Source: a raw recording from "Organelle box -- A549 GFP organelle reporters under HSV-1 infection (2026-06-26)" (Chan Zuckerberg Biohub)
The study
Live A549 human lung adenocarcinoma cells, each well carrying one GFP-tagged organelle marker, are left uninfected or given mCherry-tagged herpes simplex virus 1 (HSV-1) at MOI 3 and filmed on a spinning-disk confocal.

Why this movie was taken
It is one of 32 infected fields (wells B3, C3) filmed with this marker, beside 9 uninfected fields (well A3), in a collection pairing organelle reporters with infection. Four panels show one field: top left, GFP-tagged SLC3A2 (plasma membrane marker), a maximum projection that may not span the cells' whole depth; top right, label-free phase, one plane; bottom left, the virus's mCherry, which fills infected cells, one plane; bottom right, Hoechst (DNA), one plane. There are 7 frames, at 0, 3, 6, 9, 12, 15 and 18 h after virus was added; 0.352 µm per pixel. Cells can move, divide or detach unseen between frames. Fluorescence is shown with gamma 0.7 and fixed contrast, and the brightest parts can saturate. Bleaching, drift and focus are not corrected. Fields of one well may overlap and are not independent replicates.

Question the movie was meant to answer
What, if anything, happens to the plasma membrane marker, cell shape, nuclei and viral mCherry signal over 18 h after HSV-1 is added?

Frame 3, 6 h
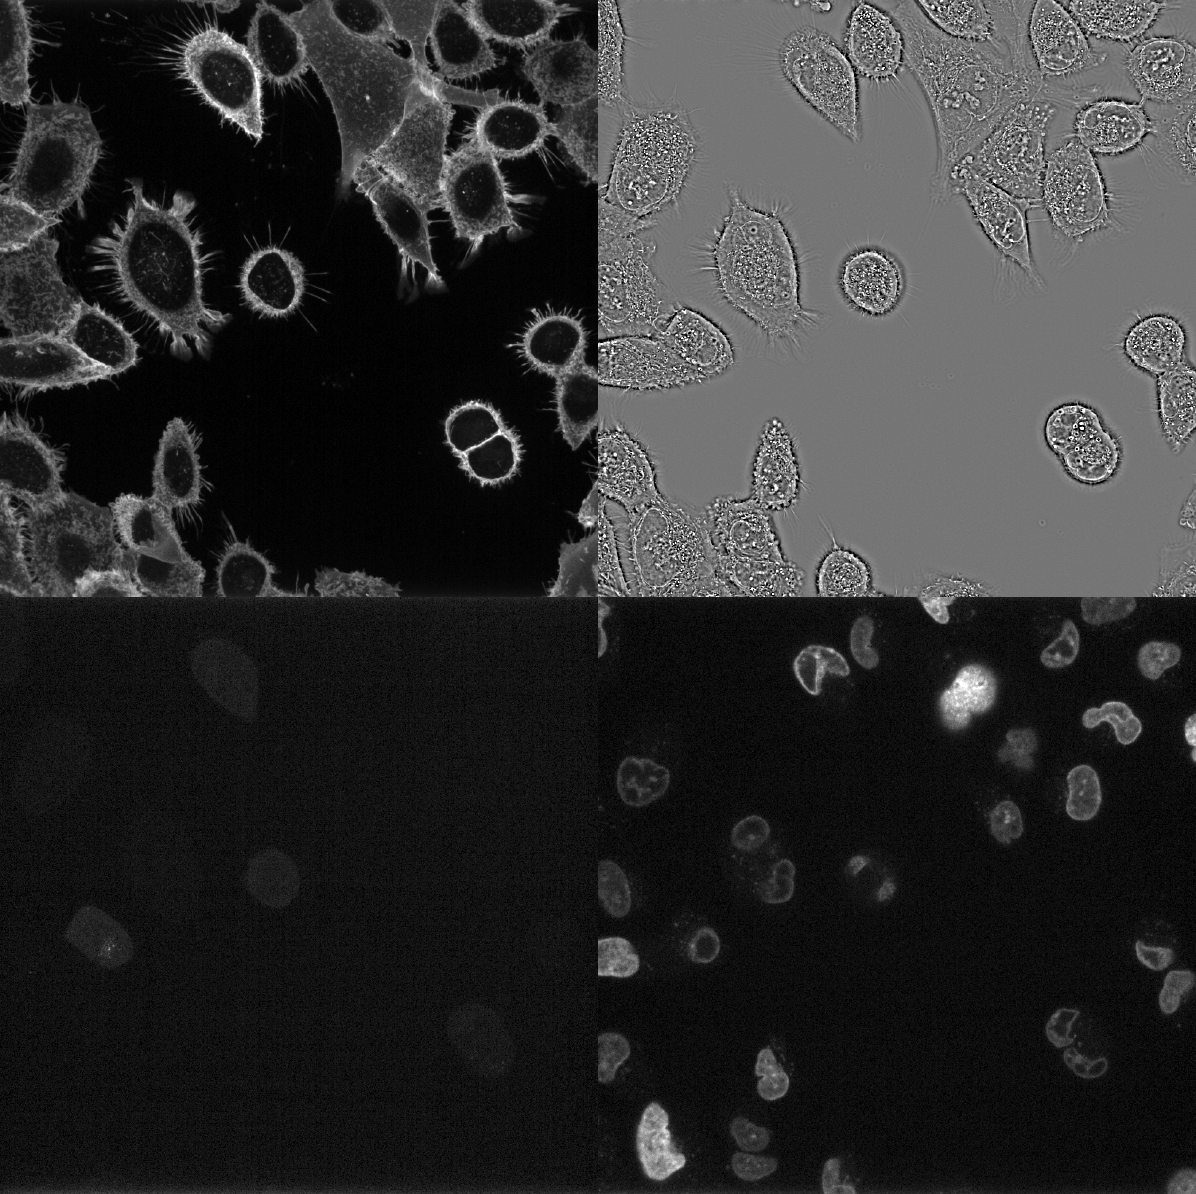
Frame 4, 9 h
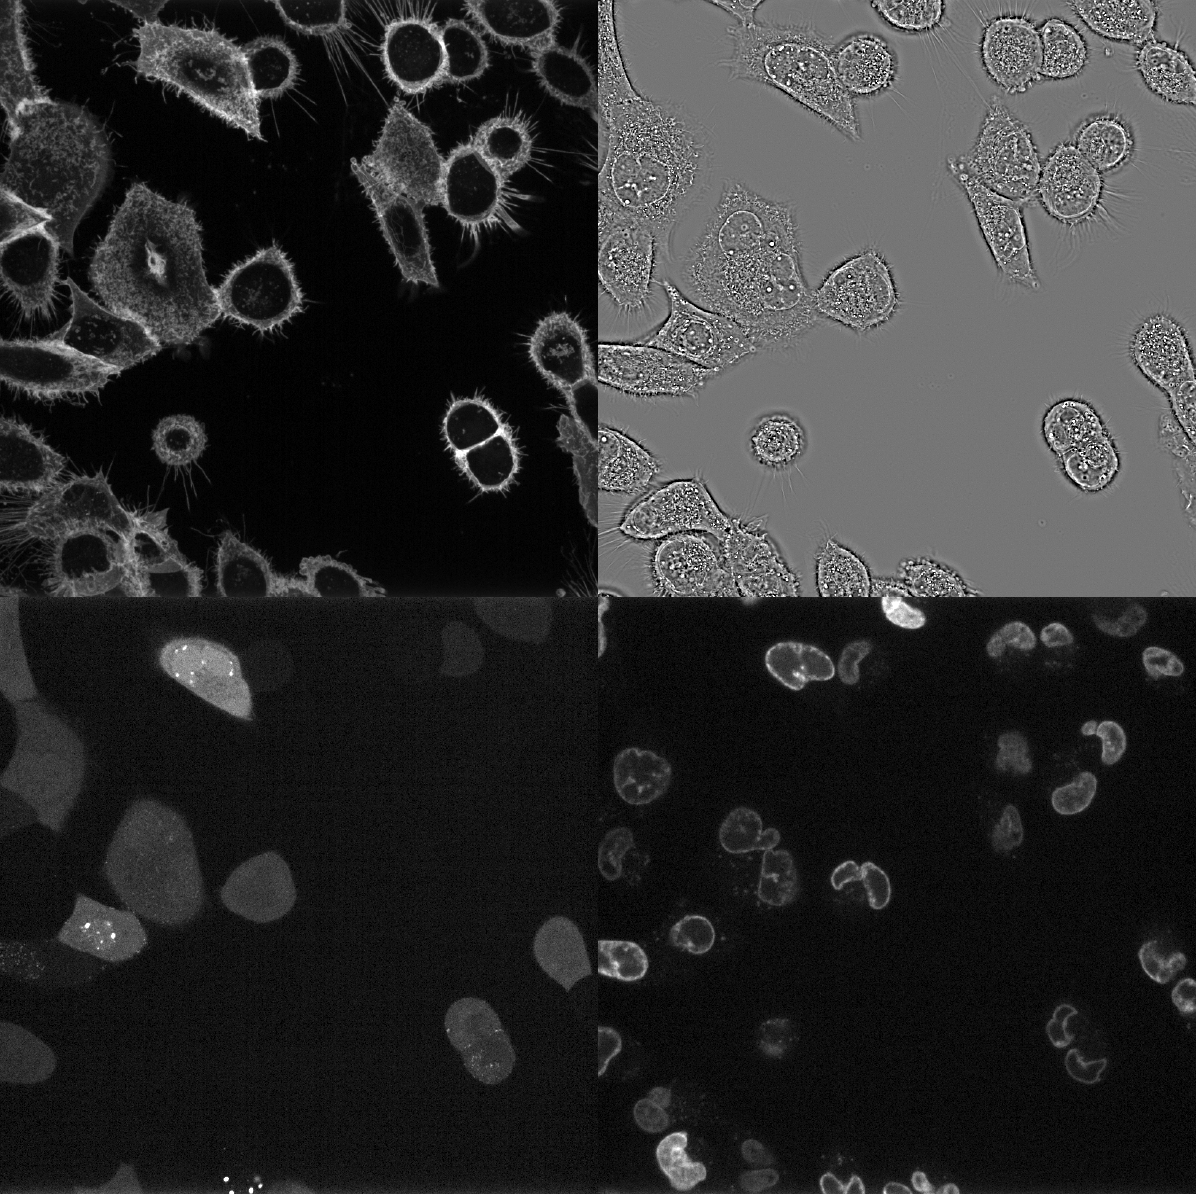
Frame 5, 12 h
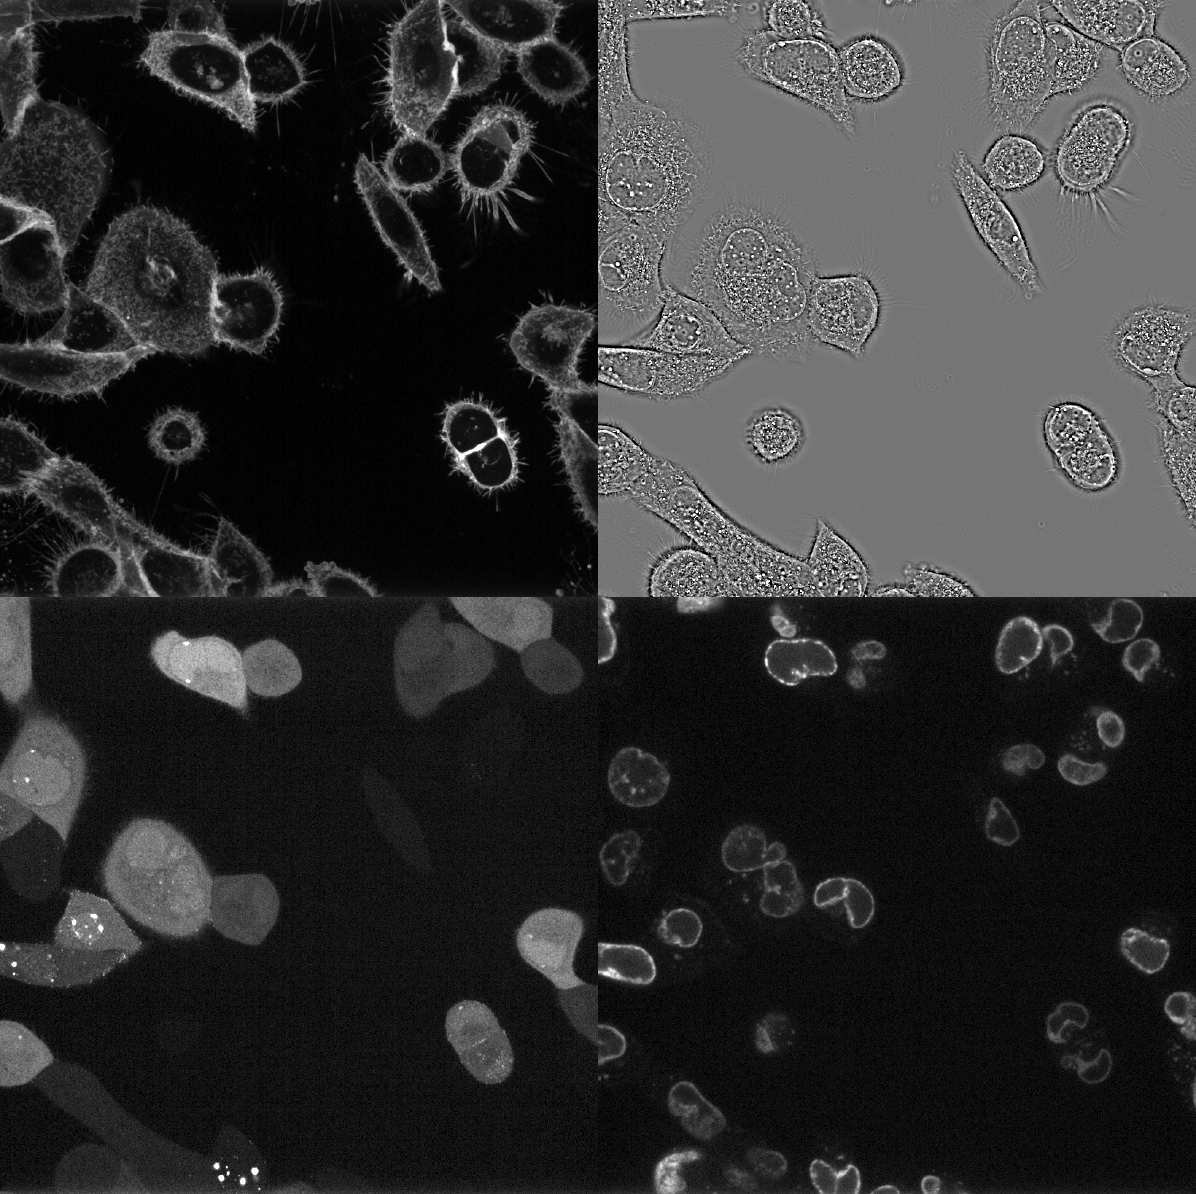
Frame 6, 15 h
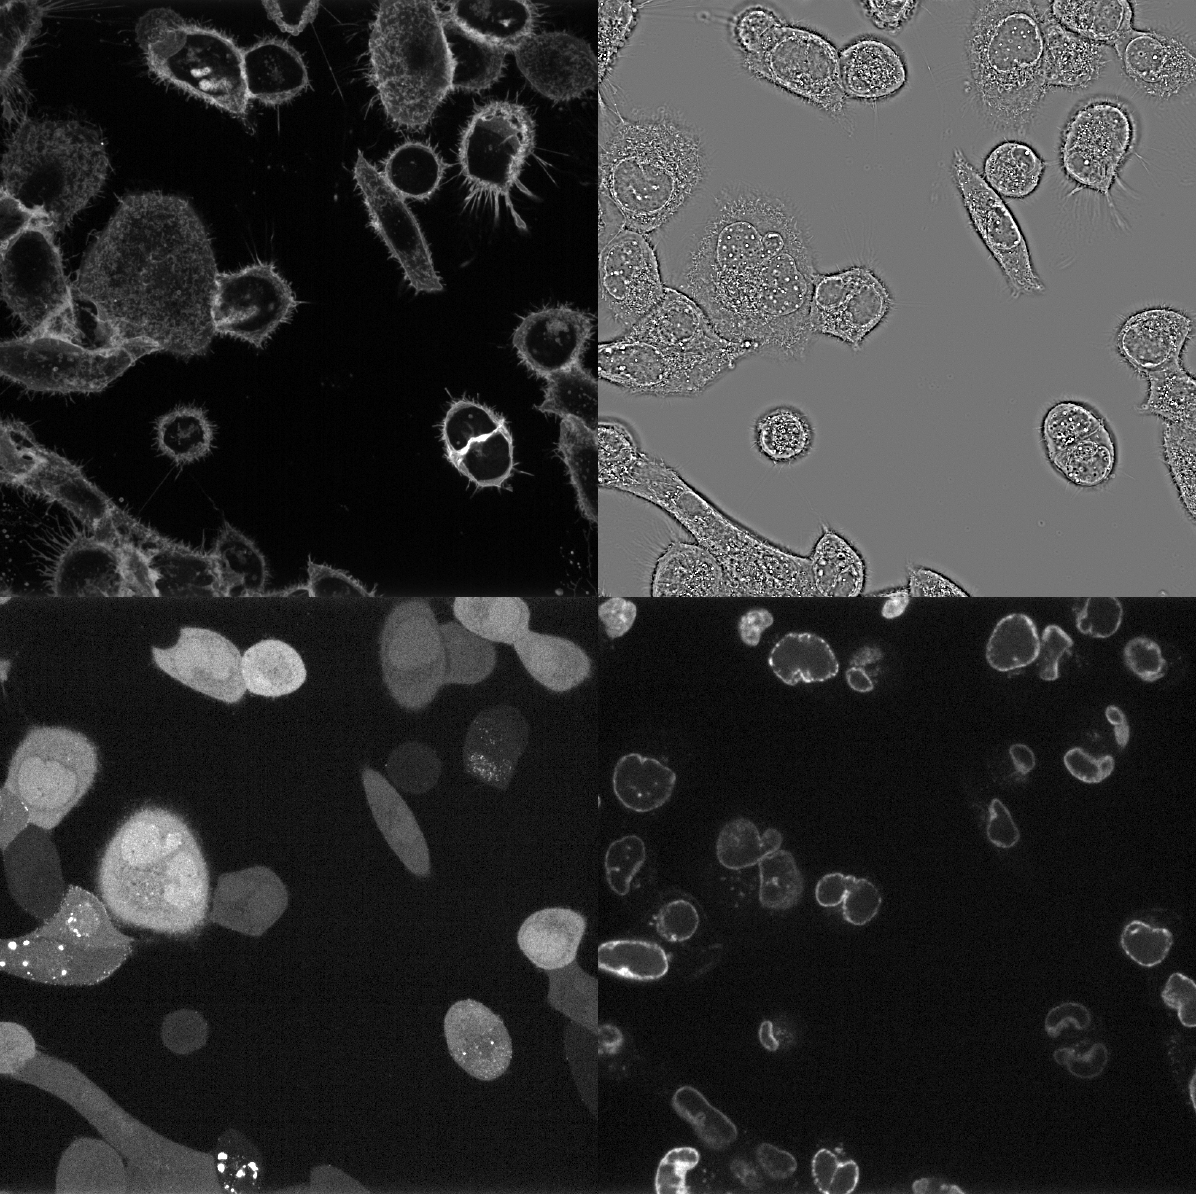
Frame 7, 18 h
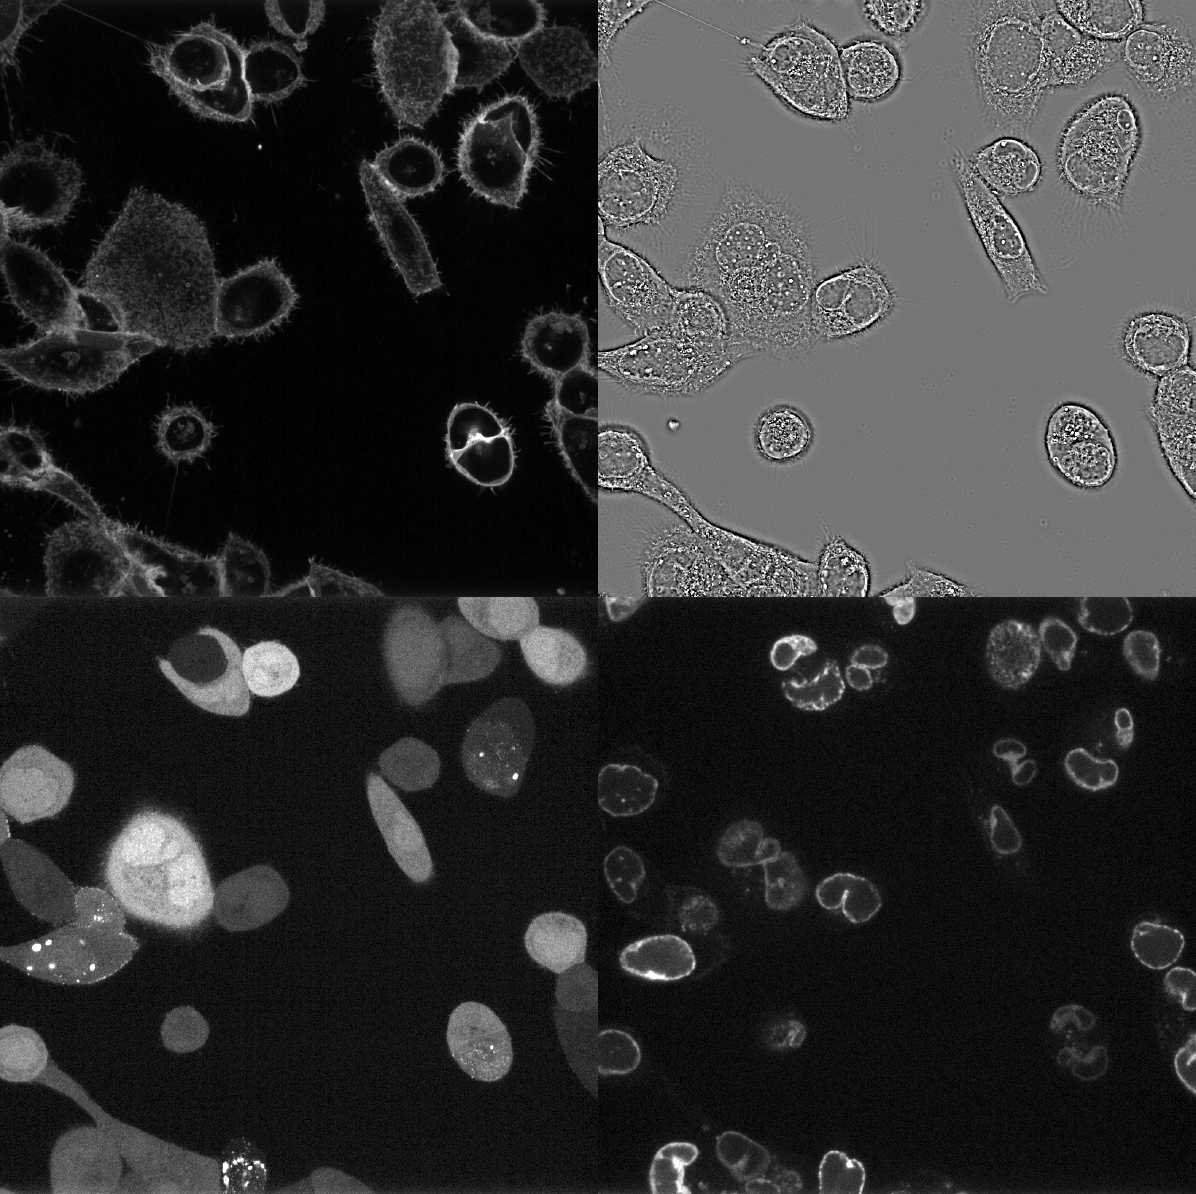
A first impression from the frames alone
A strongly infected cell surrounds a neighbour that carries much less viral mCherry. At 15 h the teardrop cell's mCherry has a notch at one end where a small round cell presses in. At 18 h mCherry forms a crescent around a sharply circular dim region ringed by SLC3A2, and the teardrop cell's DNA rim is indented. The dim region holds about an eighth of the teardrop cell's mCherry, so the two cytoplasms have probably not mixed. Entosis-like invasion, engulfment or deep overlap could each produce this. Enclosure would offer a possible cell-in-cell route for virus spread or for removal of a neighbour; that role is a guess. A large vacuole is less likely, given the cell pressing in at 15 h, but is not excluded.

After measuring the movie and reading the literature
Infected cell cups a later-infected neighbour
In one case, a small cell with no detectable viral fluorescence met a strongly infected cell and by 18 hours lay about three-quarters wrapped by it, still separate; a shallower cup elsewhere came apart within 3 hours, so full swallowing is not shown.

What cannot be tested comes first: these movies hold no z-stack, no frame after 18 h and 3 h gaps, so enclosure, its cause and any part in spread are untested. What is seen is one deep cup in one of four infected fields.

At 12 h a small cell with its own nucleus and no detectable viral mCherry touches the upper edge of a strongly infected teardrop cell. At 15 h a cell of the same kind, still at background, occupies a notch in that cell, its SLC3A2 disc partly overlying the host. At 18 h the host's mCherry is a crescent around a round region 20 µm wide, ringed by SLC3A2. The region contains a separate nucleus, so it is not a vacuole.

The inner mCherry is 0.137 of the host's, with a sharp step and a flat interior, so the cytoplasms have almost certainly not mixed. The neighbour's DNA becomes strongly rimmed only at 18 h, which suggests its own early infection; light from host sheets above or below is not excluded.

"Surrounds" is too strong. The host covers about 77% of the perimeter in the mCherry plane; along the rest the inner cell meets dark medium in mCherry and phase. SLC3A2 is brighter on the wrapped side (104 against 58), as two membranes would give, but the projection adds host cortex. Projection could also create the GFP nesting by itself. It cannot create the crescent or the displaced nuclei, since mCherry and Hoechst are single planes.

Other fields speak against enclosure. None of three shows so deep a wrap, but in B_3_14 a bright cell cups a dim round neighbour at 9 h (0.61) and the two are separate convex cells by 12 h. In C_3_15 two shallower pairs persist or flatten. Cups between rounding infected cells are thus recurrent and can be temporary. Empty gaps also score up to 0.86 in the scan, so each hit needed viewing. Two uninfected fields show no nested cells by eye, but stay flat and lack a contrasting label.

Rounding with loss of adhesion is an established setting for entosis, and partial and complete structures in adherent cancer cells are published (PMC5505699). HSV-1 work found here concerns virion uptake, not whole cells (PMC3312246). Ten searches found no HSV-1 cell-in-cell report, a limited negative. Contact by 12 h and mCherry at 18 h fit transfer from the host, but late independent infection fits as well. The archive's raw GFP and phase stacks could show whether the cup is closed.

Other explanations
1. Mostly vertical overlap, neighbour over or under a host displaced in the mCherry plane: about 17%. For: 15 h GFP disc overlies the host. Against: host mCherry is excluded across the whole disc in a single plane.
2. Complete entosis or engulfment closed outside the imaged plane: about 10%. For: 77% wrap, round intact inner cell, brighter SLC3A2 on the wrapped side. Against: open side in mCherry and phase; no degradation; the B_3_14 cup came apart.
3. Daughter cells or incomplete fusion: about 2%. Against: cell came from outside without mCherry while the host was already bright.
4. Vacuole: under 1%. Against: it holds a nucleus.
Side question: inner mCherry is host light from above or below rather than its own, about 20%. Against: flat to the open edge, and DNA newly rimmed.

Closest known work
Nearest: PMC5505699 (opened, passages): mitosis-driven entosis in adherent epithelial and cancer lines, with partial and complete structures in taxol-treated MCF7. Same: a rounded live cell taken in by an adherent neighbour of the same kind. Differs: no virus in the passages read, and the inner cell is mitotic; here the inner nucleus is interphase and the wrap is open. What is left as new: one such partial structure between two HSV-1-infected A549 cells at different stages of infection.
PMC3312246 (opened, passages): phagocytosis-like uptake of herpesvirus particles, HSV-1 included, by ocular cells; virions, not whole cells.
PMC9102690 (opened, keyword search): entosis review; no hit for 'virus', 'viral' or 'A549'.
PMC12524069, PMC10190626 (search abstracts only): actomyosin-driven entosis, no virus.
Ten searches found no HSV-1 cell-in-cell report; limited to open titles and abstracts.

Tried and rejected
- Automatic scan for dim nucleated discs ringed by brighter mCherry (a check failed on image size; rerun). It finds the known case at 0.82, but several hits score as high or higher (to 0.86): gaps or mCherry-negative areas at background level. The score alone is not specific; the top 14 and 15 further hits were viewed.
- My first draft called the event unmatched except for shallow pairs; following the hits in time found the B_3_14 cup that came apart, and I lowered the enclosure reading.
- Nuclear solidity as a measure of host indentation: segmentation merged nuclei at 18 h; not used.
- Vacuole, sideways glare, saturation and fusion judged unlikely.

